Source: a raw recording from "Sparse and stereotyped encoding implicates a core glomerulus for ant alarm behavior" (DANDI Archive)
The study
The authors image the antennal lobe, the brain's first smell centre, in living clonal raider ants (Ooceraea biroi) while giving alarm pheromones, general odorants or a control. They ask how alarm pheromones are represented across its glomeruli and how alike this is between individuals.

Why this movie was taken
It is one of many recordings, from the unilateral alarm pheromone experiment, and was not chosen for what it shows. It is a negative control: paraffin oil alone, given from 2.3 to 7.3 s. The worker is 98-104 days into adulthood (ie1-DsRed, ObirOrco-QF2, 15xQUAS-GCaMP6s). GCaMP6s in olfactory sensory neuron axons brightens as calcium rises. Right antennal lobe; up is lateral, right is anterior, though the picture may be rotated or mirrored. Left panel: fluorescence, dim planes brightened. Right panel: largest dF/F among planes against the first two volumes, black 0% or less, white +150%; falls are not shown. Two-photon maximum projection of 8 of 33 planes, 15 µm apart, 35-140 µm deep, so depth is lost. 40 volumes, 0 to 47.18 s, about 1.2 s apart; 0.385 µm per pixel. Sideways movement was corrected; drift in depth and bleaching were not, and movement can cause speckle, patches or bright edges at right.

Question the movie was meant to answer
Does calcium signal in the antennal lobe change when paraffin oil alone is given, and if so, when and where?

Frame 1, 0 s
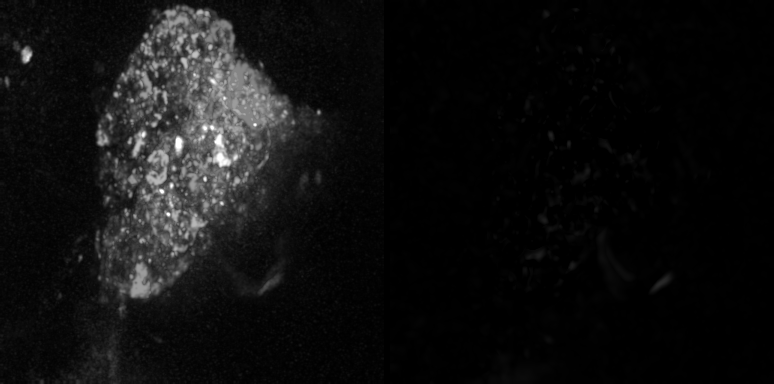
The right antennal lobe is where axons of olfactory sensory neurons arrive from the antenna and sort into glomeruli. In insects generally, neurons expressing the same odorant receptor converge on the same glomerulus, and clonal raider ants have about 500 of them (PMC11265976). Odorant binding opens receptor channels built with the co-receptor Orco. The resulting spikes let calcium into the axon terminals, which release transmitter onto projection neurons and local interneurons. Here the Orco driver puts GCaMP6s in the sensory axons only, so the movie reports input to the lobe, not its output. Paraffin oil alone, due at 2.3 s, asks whether solvent and delivery, without added odorant, excite these axons.

The lobe shows its starting state. Axons already fill it with a patchy, granular signal, and a few compact spots and one ring-like profile stand out. This brightness mixes GCaMP6s level, axon density and resting calcium, so bright spots need not be active; the projection also overlaps glomeruli from different depths. The patch at the anterior-lateral edge may be a denser axon bundle or neuropil, but part of it sits at one flat brightness ceiling, so its smoothness is not purely anatomical. The dF/F map is almost empty, as it must be in a baseline volume, and its faint flecks, including streaks beyond the lobe, probably reflect noise or slight movement.

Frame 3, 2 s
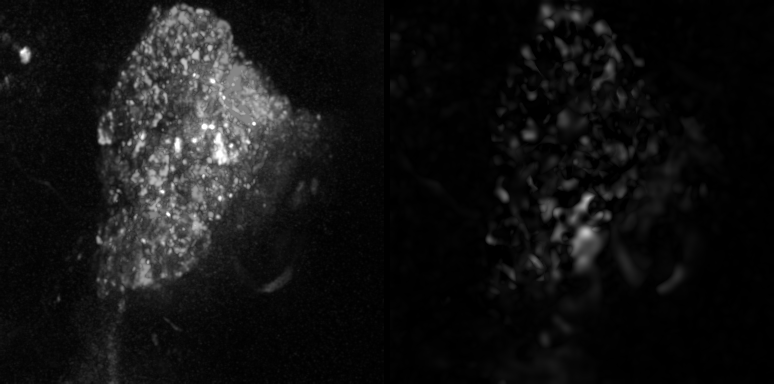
The brain has probably shifted in depth, so the scan now samples different axons; this is not convincing evidence that the sensory neurons responded. The lobe barely changes over the first second. By the next volume its fine texture is replaced unevenly: most strongly in the medial half and toward the lateral apex, while the bright central cluster and the streaks near the posterior edge are almost unchanged. The ring-like profile blurs, the bright medial tip dims, and the rounded medial-anterior margin fills in. That margin carries the strongest dF/F patch, as expected if labelled neuropil moved into planes that were dim at baseline. Thin strands also appear outside the lobe, where sensory terminals are not expected. Calcium entry would brighten axons in place rather than rearrange them.

The shift falls at about the start of delivery. Muscle contraction or a startle-like movement could cause it. An air jolt is less likely if, as this laboratory describes for its olfactometer, total airflow over the antennae is constant and part of it is only rerouted through the vial (PMC11265976). A small calcium rise could be hidden beneath. A real glomerular response should keep a stable outline, rise and then decay.

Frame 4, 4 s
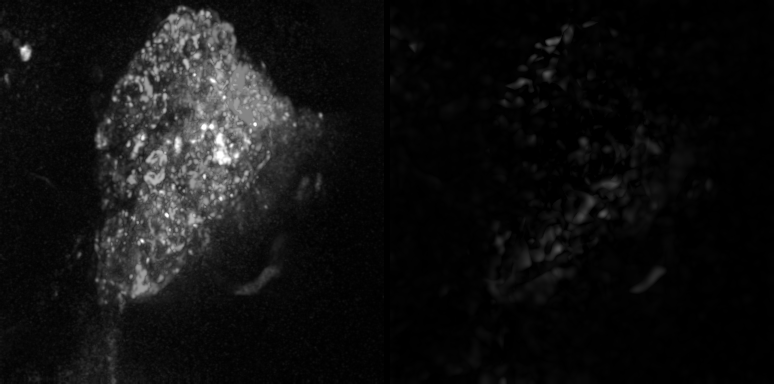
The brain has probably moved most of the way back toward its resting depth, which strengthens the view that the change at 2 s was movement and not sensory input. The ring-like profile and bright medial tip reappear together, and the rounded medial-anterior margin retracts to its oblique edge. The strong dF/F patch on that margin disappears with it, although oil delivery is still under way. Calcium falling in the axons could dim that patch, but would not restore the lobe's earlier anatomy at the same moment.

Weak dF/F fragments remain along the medial-anterior side and lateral edge, and over a strand outside the lobe. They are irregular and do not match the patches seen at 2 s, so the return is probably incomplete. No glomerulus-shaped region holds a rise across these volumes. The oil has therefore evoked no clear axonal response so far, though a small or brief one could be hidden by the movement.

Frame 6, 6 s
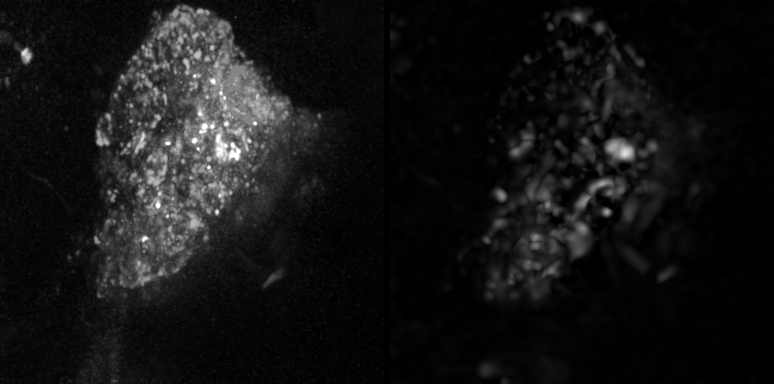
The brain has probably shifted in depth again, so most of this new signal is better explained by different axons entering the scan than by the sensory neurons responding. The movement seems to build up. At 5 s the ring-like profile and bright medial tip are still there, but the medial texture and the strand outside the lobe have already changed, and weak dF/F appears medially and beyond the margin. By 6 s the ring has blurred into a filled oval, the tip has dimmed and the medial-anterior margin bulges outward, much as at 2 s. This time the central cluster and posterior streaks, which hardly changed at 2 s, rearrange too, so the displacement reaches further through the lobe.

The strongest dF/F is a compact patch beside the brightest central cluster, with a weaker rise starting on the posterior streaks. The central patch is about the shape a responding glomerulus might have, but it appears in a single volume as that cluster's own spots rearrange, so calcium entry cannot be separated from displacement. It would need to persist once the anatomy returns.

Because this second shift comes mid-delivery, the switch to the oil vial alone is a weaker explanation; intermittent muscle contraction is a plausible guess.

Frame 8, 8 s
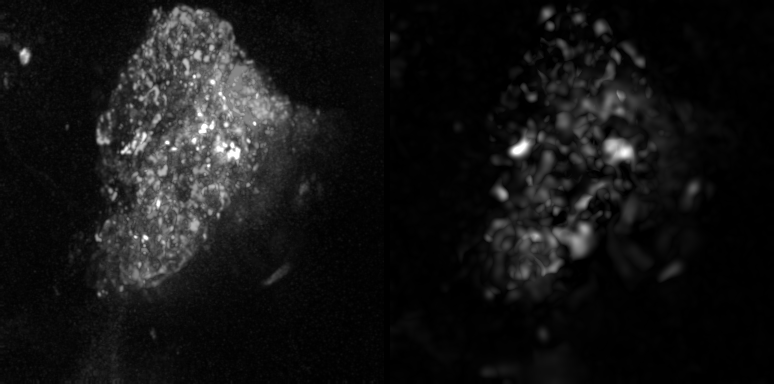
The brain has probably moved further from its baseline position as oil delivery ends at 7.3 s, and by 8 s the lobe matches its starting anatomy less well than at any earlier time. The signal beside the brightest central cluster keeps nearly the same place and outline through three volumes. A sustained calcium rise in one glomerulus would do this, but so would a bright structure held in planes that were dim at baseline. The second reading is favoured because the cluster's own spots stay rearranged throughout and the cluster as a whole becomes no brighter.

The medial-anterior patch behaves differently: it fades at 7 s, when the strand outside the lobe takes a bent form, and returns with the straighter strand at 8 s. That coupling points to displacement. The ring-like profile, still a blurred oval at 7 s, is gone at 8 s.

Near the posterior edge, a cluster of short streaks carries weak dF/F at 6 and 7 s and brightens sharply at 8 s, while its texture departs from baseline. Calcium entry is possible there, but a peak at the moment of greatest displacement cannot be tied to the oil.

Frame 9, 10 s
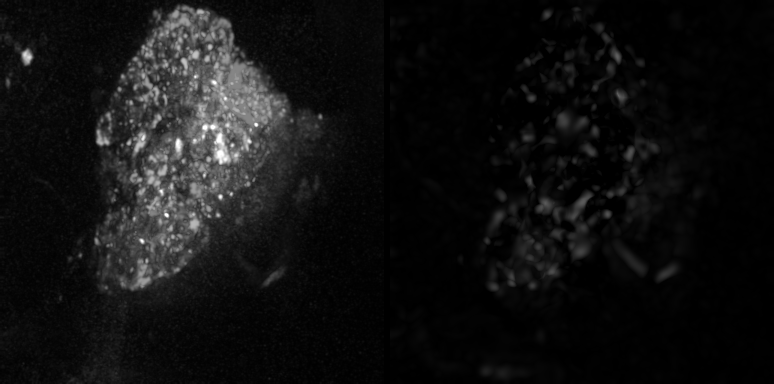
The brain has probably moved part of the way back toward its baseline position, and the apparent responses have gone with the displacement. The return is uneven. The central cluster's spots have regrouped into an elongated clump and the posterior streaks look almost as they did at the start; at both sites the strong dF/F of 8 s nearly vanishes. The medial half has not returned: its tip is still dim and its margin still rounded, and a weak medial-anterior dF/F remnant stays there.

Oil delivery ended at 7.3 s, so calcium clearing from the sensory axons could also lower the signal. Indicator speed alone does not settle this, because in mouse sensory neurons GCaMP6s fades after a single spike with a time constant of about 0.7 s (PMC5898788). But clearance should dim a glomerulus in place, not rearrange its texture, and here the signal falls exactly where the starting anatomy is restored.

The strand outside the lobe is bent again, with a newly visible limb, and scattered weak dF/F remains. No convincing response to the oil has emerged.

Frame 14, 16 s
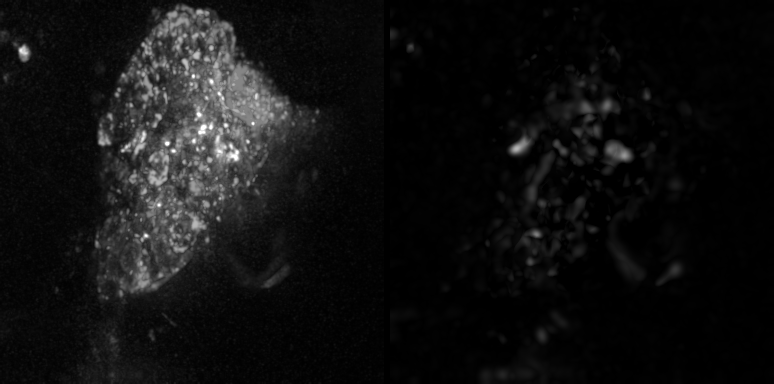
The brain has probably settled near its baseline depth and then shifted again, well after the oil ended at 7.3 s. From 11 to 13 s the ring-like profile sharpens, the medial tip, still dim at 11 s, brightens again, the rounded margin draws back, and dF/F falls to weak medial remnants. The sensory axons therefore show no lasting rise after delivery.

By 15 s the medial tip has dimmed, the central cluster's spots have rearranged and the strand outside the lobe is bent. Two compact dF/F patches appear together, beside the central cluster and on the posterior streaks, and both persist at 16 s. The ring is recognisable again by then, but the texture at these two sites is still displaced. These seem to be the same two sites that brightened around 8 s and faded as the anatomy returned. Their recurrence with displacement, without oil, suggests bright axon structures re-entering the scanned planes. Spontaneous or movement-related calcium entry remains possible at both sites, but a direct response to the oil is now less likely.

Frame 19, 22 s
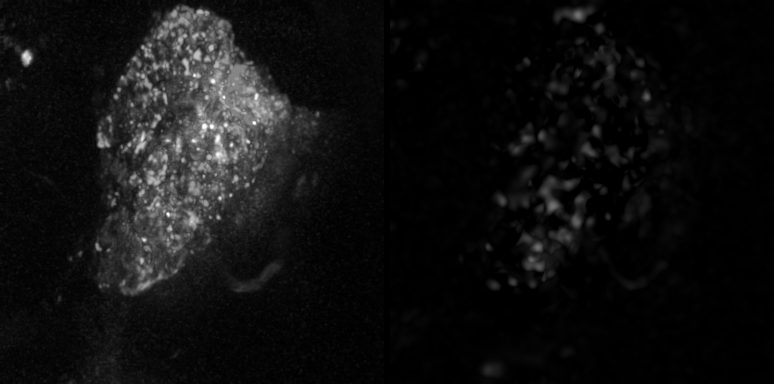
The brain has probably settled again and then shifted once more, with no sign of a lasting rise in the sensory axons. The central patch collapses by 17 s and the streak patch drops to a weak remnant, and dF/F is almost empty at 18-19 s while the ring-like profile is clear. A short calcium event could also clear about this fast, so the better evidence is anatomical: both sites regain their starting texture as their signal goes.

At 21 s the posterior streaks brighten again and the outside strand resembles its 16 s form, yet the central patch stays absent. The two sites are therefore not as tightly linked as the 16 s volumes suggested. The central cluster is also less rearranged at 21 s than at 15-16 s, so a small difference in depth or tilt probably separates them, although a brief spontaneous calcium event at the central site at 15-16 s is not excluded.

By 22 s the ring is blurred but still recognisable, the strand becomes a smooth curve, and fragmented dF/F spreads across the lobe, densest medially, with a patch at the lateral apex. That pattern again fits movement better than glomerular activation, nearly 15 s after delivery ended.

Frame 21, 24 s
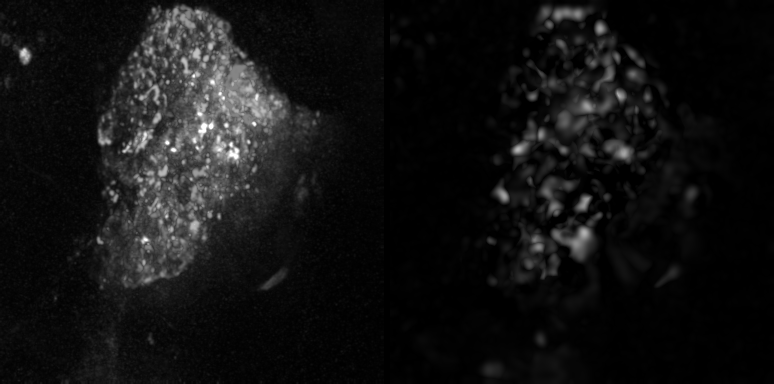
The brain has probably swung back close to its baseline depth and then shifted again, further than at 22 s, so the widespread new signal is weak evidence for activity in the sensory axons. At 23 s the ring-like profile sharpens, the lobe matches its starting anatomy more closely than at any time since the first second, and most dF/F disappears, leaving small medial remnants. One volume later the ring is lost, the medial tip dims, the medial-anterior margin bulges and the outside strand shortens to a stub. Curved axon profiles now surround a dimmer posterior area that looked granular before.

The strongest dF/F patches lie on the medial-anterior margin, beside the central cluster and on the posterior streaks, sites that brightened during earlier displacements. Their joint return nearly 17 s after oil ended strengthens the case that the central patch at 6-8 s was displacement too. Patches at the lateral apex and outside the lobe also fit movement. Spontaneous calcium entry could still contribute, but no glomerulus-shaped rise stands out while the anatomy is stable.

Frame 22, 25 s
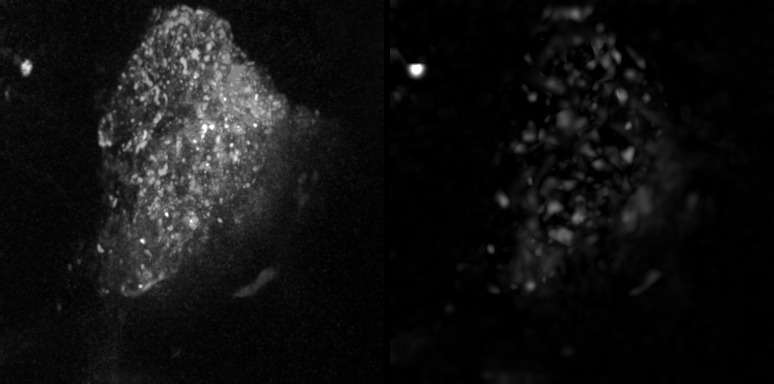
The brain has probably moved again without returning to its baseline position, and the strongest dF/F now comes from displacement. The compact bright structure posterior to the lobe shifts medially by about 5 µm, most of its own 6 µm length, without becoming clearly brighter, yet a saturated dF/F spot appears at its new position, where there was little signal at baseline. Its identity is unknown. Fainter profiles beside it move the same way while the posterior edge, ring region and lateral apex of the lobe stay put. That suggests tilt or deformation of the tissue there. Because each optical plane was realigned separately, one misplaced plane could look the same. Depth shifts alone are therefore too simple an account.

Within the lobe, the medial-anterior margin retracts from its bulge and its large dF/F patch mostly disappears as the outside strand lengthens. The patches beside the central cluster and on the posterior streaks also weaken, while smaller ones form a new mosaic in the medial half. Sensory axons replaced by differently placed neighbours would produce this mixture of gains and losses. Some spontaneous calcium entry could be hidden in it, but no glomerulus shows a distinct rise, about 18 s after the oil ended.

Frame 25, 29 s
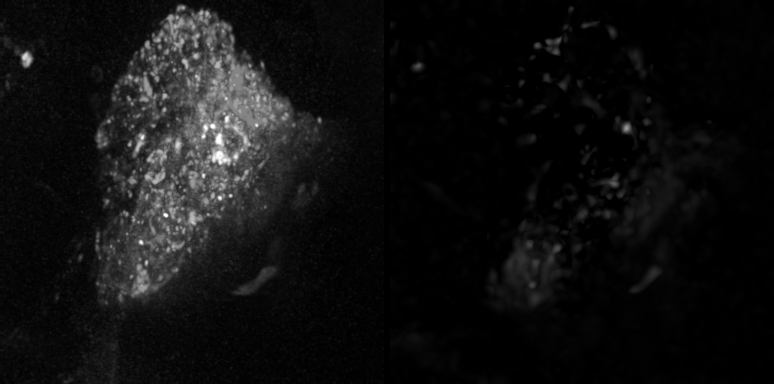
The brain has probably stayed displaced until 28 s, then moved back closer to its baseline position within one volume. At 27 s the ring-like profile is only a blurred oval and by 28 s it is hardly recognisable, while dF/F patches build on the posterior streaks and beside the central cluster. At 29 s the ring and bright medial tip return and both patches collapse, so these sites again follow position rather than a sustained rise in the sensory axons. The bright structure posterior to the lobe supports this: by 27 s it has moved back laterally and its dF/F spot is gone, though it looks about as bright.

One small spot is different. It lies just anterior-lateral to the central cluster, on the rim of a second ring-like profile that stands out there at 29 s. It is weak at 25 s, strengthens by 27-28 s and survives the return. Spontaneous calcium entry is possible, but the spot is tiny, and displacement of that second ring's edge could also explain it. Faint dF/F over the medial tip and beyond the anterior margin shows that the return is incomplete. Nearly 22 s after the oil ended, neither finding points to an oil response.

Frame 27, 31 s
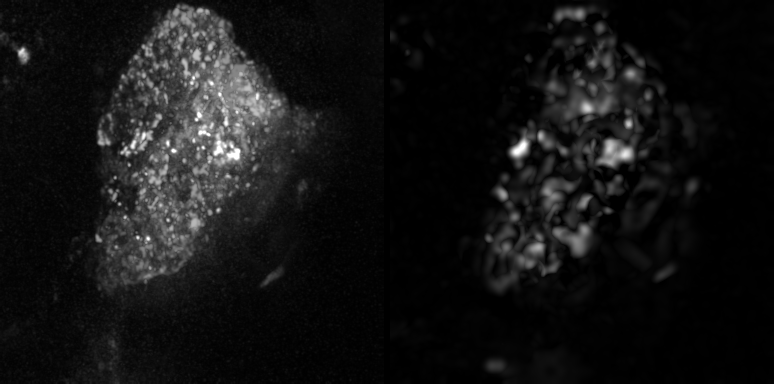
The brain has probably shifted in two steps, first subtly and then strongly, so the broad rise at 31 s is better explained by different axons entering the scan than by sensory neurons firing together. At 30 s the outside strand holds and the medial tip dims only in part, but the second ring beside the central cluster is lost, the cluster loses many of its bright spots and the first ring blurs. dF/F stays low because the map hides falls, so an almost empty map does not by itself prove a return to baseline.

By 31 s the tip has dimmed further, the strand is a short stub, and dF/F recurs beside the central cluster and on the posterior streaks, joined by a hazier area lateral to the cluster. Spontaneous calcium entry could contribute, but the axon texture changes with it. The small spot noted at 29 s nearly fades at 30 s and returns at 31 s, which weakens the case for sustained activity there. Nearly 24 s after the oil ended, none of this suggests an oil response.

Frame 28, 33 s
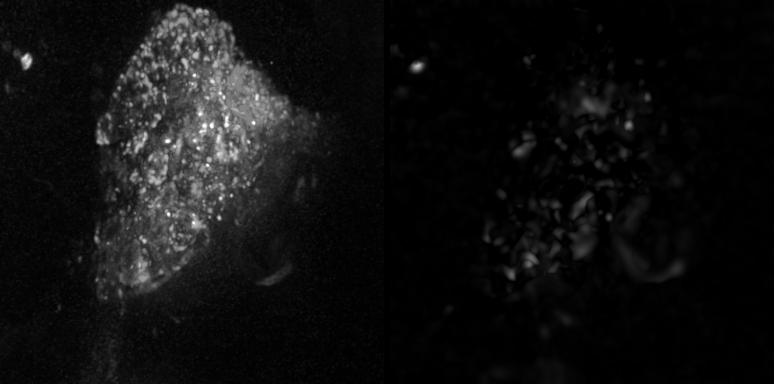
The lobe has probably swung most of the way back toward its baseline depth while staying slightly tilted or deformed, so the widespread loss of signal is unlikely to be calcium leaving the sensory axons. The strong dF/F beside the central cluster disappears within one volume as its compact bright clump gives way to scattered spots. The posterior streaks weaken sharply, and bright axons reappear near the medial tip. Calcium clearance would dim these sites without rearranging them.

The return is incomplete. The bright structure posterior to the lobe again sits more medially, by about 2 µm, roughly half its shift at 25 s, and regains a weaker dF/F spot, while the lateral apex hardly moves. The outside strand now forms a long, faint crescent.

A dim haze lateral to the central cluster and a small spot at its anterior-lateral side keep nearly the same places. Fading spontaneous calcium could explain the haze, but so could residual displacement. Some 25 s after the oil ended, neither suggests a response to it.

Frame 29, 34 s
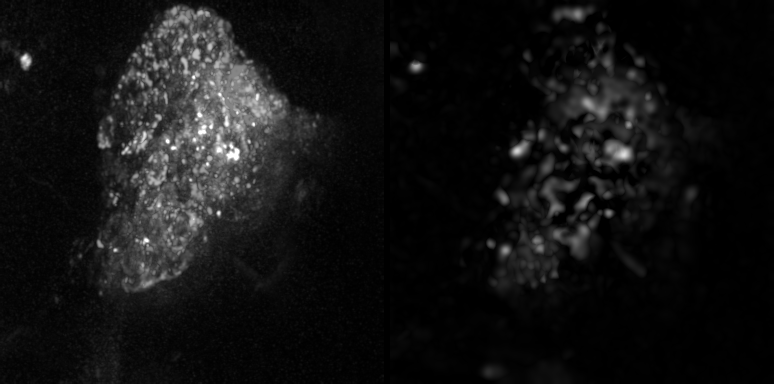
The lobe has probably swung away from its baseline depth again within one volume, so the renewed signal is better explained by different axons entering the scan than by sensory neurons firing. The compact bright clump of the central cluster returns with its strong dF/F patch, and the posterior streaks brighten as their texture changes. Meanwhile the ring-like profile blurs, the medial tip dims, and the outside crescent gives way to a faint bent strand. Weaker dF/F also spreads through the medial half and to the lateral apex.

The bright structure posterior to the lobe stays where it was at 33 s and keeps its dF/F spot while the lobe's texture changes, so depth shift and tilt or deformation probably vary partly independently.

The haze lateral to the central cluster keeps its brightest core but widens and strengthens, which weakens the 33 s suggestion of fading calcium. Spontaneous activity there remains possible, but about 27 s after the oil ended, a response to it is unlikely.

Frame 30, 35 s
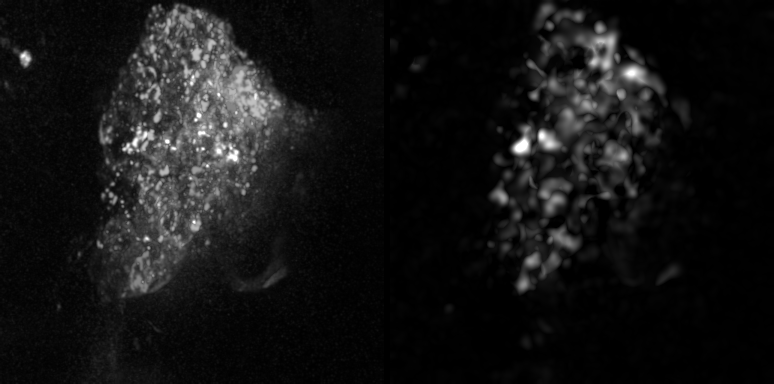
The lobe has probably moved into a different displaced position instead of returning to baseline, so the broad, fragmented dF/F is better explained by relocated axons than by many sensory neurons firing together. Axon texture is replaced across the lobe, the medial-anterior bulge retracts to an oblique edge, and the outside strand brightens into a crescent. The bright structure posterior to the lobe edges back laterally and its dF/F spot nearly vanishes, so it again does not track the lobe's own change.

The sites also separate. The posterior streaks brighten strongly and gain a second patch beside them, while the central cluster's patch weakens and the haze lateral to it breaks up. A new compact patch appears near the smoother anterior-lateral area. Spontaneous calcium entry could contribute at the streaks or this new patch, but each would need to outlast the displacement. About 28 s after the oil ended, neither is likely to be a response to it.

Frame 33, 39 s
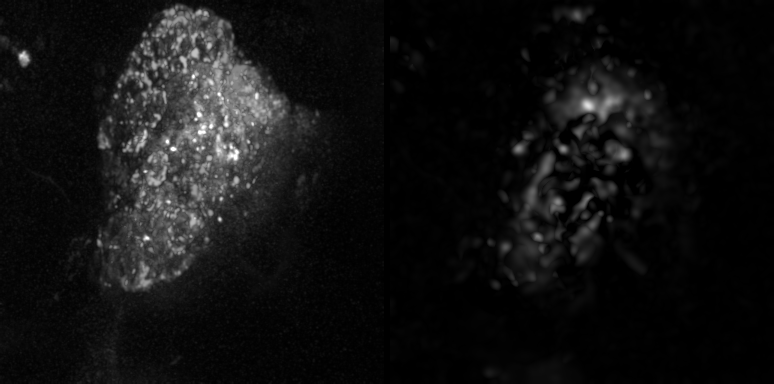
The lobe has probably held a similar displaced position until 38 s, then moved abruptly to a different one by 39 s. In the last step the outside crescent disappears, the medial-anterior margin rounds out and the axon texture is replaced. The posterior-streak signal collapses, the anterior-lateral patch nearly vanishes and the lateral-apex patch weakens. The anterior-lateral patch singled out at 35 s therefore lasted three volumes but did not outlast the displacement, which favours movement over calcium entry.

The haze lateral to the central cluster behaves differently. It re-forms with a bright core by 36 s and keeps that core and its broad outline through the jump. Persistence alone is weak evidence for calcium, though. The axon texture beneath the haze still differs from its starting state in every one of these volumes and changes less in the jump than the rest of the lobe, and a similar haze came with the displacements at 24, 31 and 34 s. Smooth labelled neuropil held in planes that were dim at baseline would do this. Slow spontaneous calcium entry is possible but not needed. Starting over 20 s after the oil ended, the haze is unlikely to be an oil response.

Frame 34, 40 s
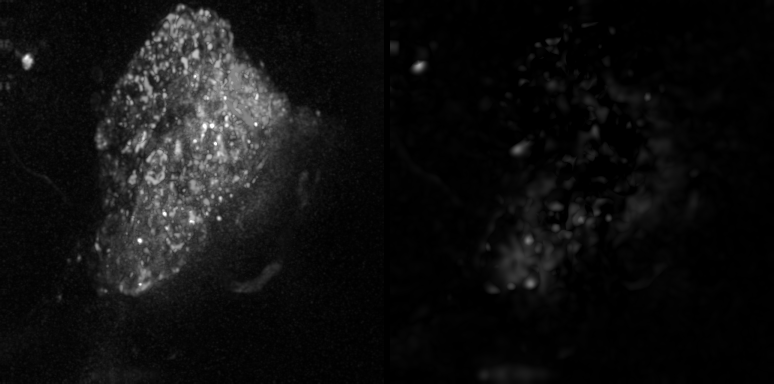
The lobe has probably swung back toward its baseline depth while staying tilted or deformed, and the haze lateral to the central cluster has gone with the displacement. Its bright core and broad outline vanish within one volume as the axon texture there changes toward its starting state and the ring-like profile sharpens. Brief calcium signals can also clear in about this time, so the returning anatomy, more than the speed, argues for displacement. A small spontaneous contribution is not excluded.

The lobe itself now looks more like it did at 29 s than at 33 s: the outside crescent returns and the medial-anterior margin retracts to an oblique edge. The bright structure posterior to the lobe, however, sits as far medially as at 33 s and regains its dF/F spot, so the two again move partly independently.

The posterior streaks keep a compact patch through this step, while diffuse dF/F with small spots collects at the medial tip, probably residual misalignment. Nearly 33 s after the oil ended, neither suggests a response to it.

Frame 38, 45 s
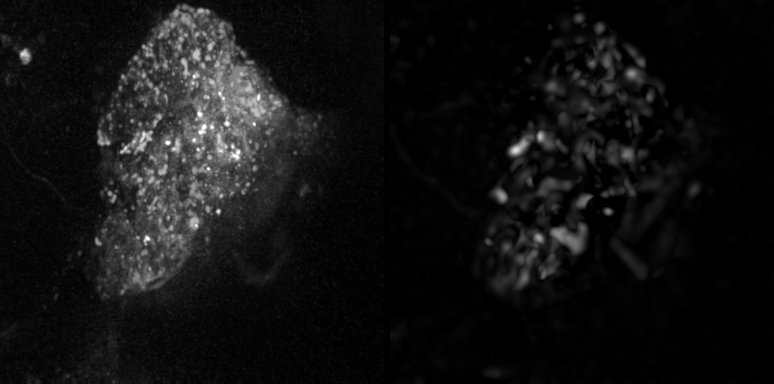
The lobe has probably come back close to its baseline position twice and left it twice, so the widespread signal at 45 s is better explained by relocated axons than by sensory neurons firing together. At 41 s the bright structure posterior to the lobe moves back laterally and loses its dF/F spot, and the patch on the posterior streaks almost vanishes with it. That supports residual tilt, not calcium, as the source of the streak patch at 40 s.

At 42 s patches appear on the medial-anterior side, the posterior edge and the streaks while the ring-like profile is still visible. They nearly disappear at 44 s, then return stronger in much the same places at 45 s, when the ring is lost, the medial tip dims and the medial-anterior margin rounds out. Partial and fuller displacement along a similar path would produce this repetition. Spontaneous calcium entry could add to it, but nearly 38 s after delivery ended, a response to the oil is unlikely.

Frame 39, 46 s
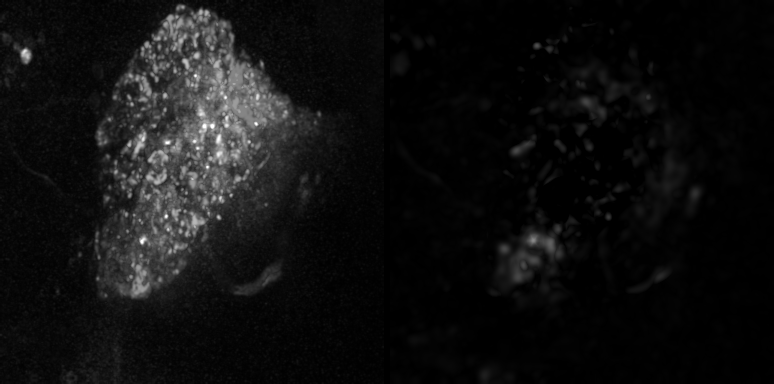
The lobe has probably swung back close to its baseline depth within one volume, so the collapse of the widespread signal is better explained by returning anatomy than by calcium leaving the sensory axons. The ring-like profile and bright medial tip reappear, the medial-anterior margin retracts to an oblique edge, and the outside strand becomes a crescent again. The medial-anterior patches disappear and the posterior streaks keep only a weak remnant as their texture rearranges.

The medial part of the lobe behaves differently: dF/F already present there at 45 s stays about as strong and becomes a distinct haze with brighter spots as the rest empties. A similar haze was left at 29 and 40 s, when the lobe was also only partly back, and the medial texture has not fully regained its starting form now. Residual displacement is therefore the likelier explanation, though the bright structure posterior to the lobe has no strong dF/F spot to mark a tilt this time. Spontaneous calcium entry into these axons is possible, but the haze lacks a clear glomerular border. Nearly 39 s after delivery ended, it is unlikely to be a response to the oil.

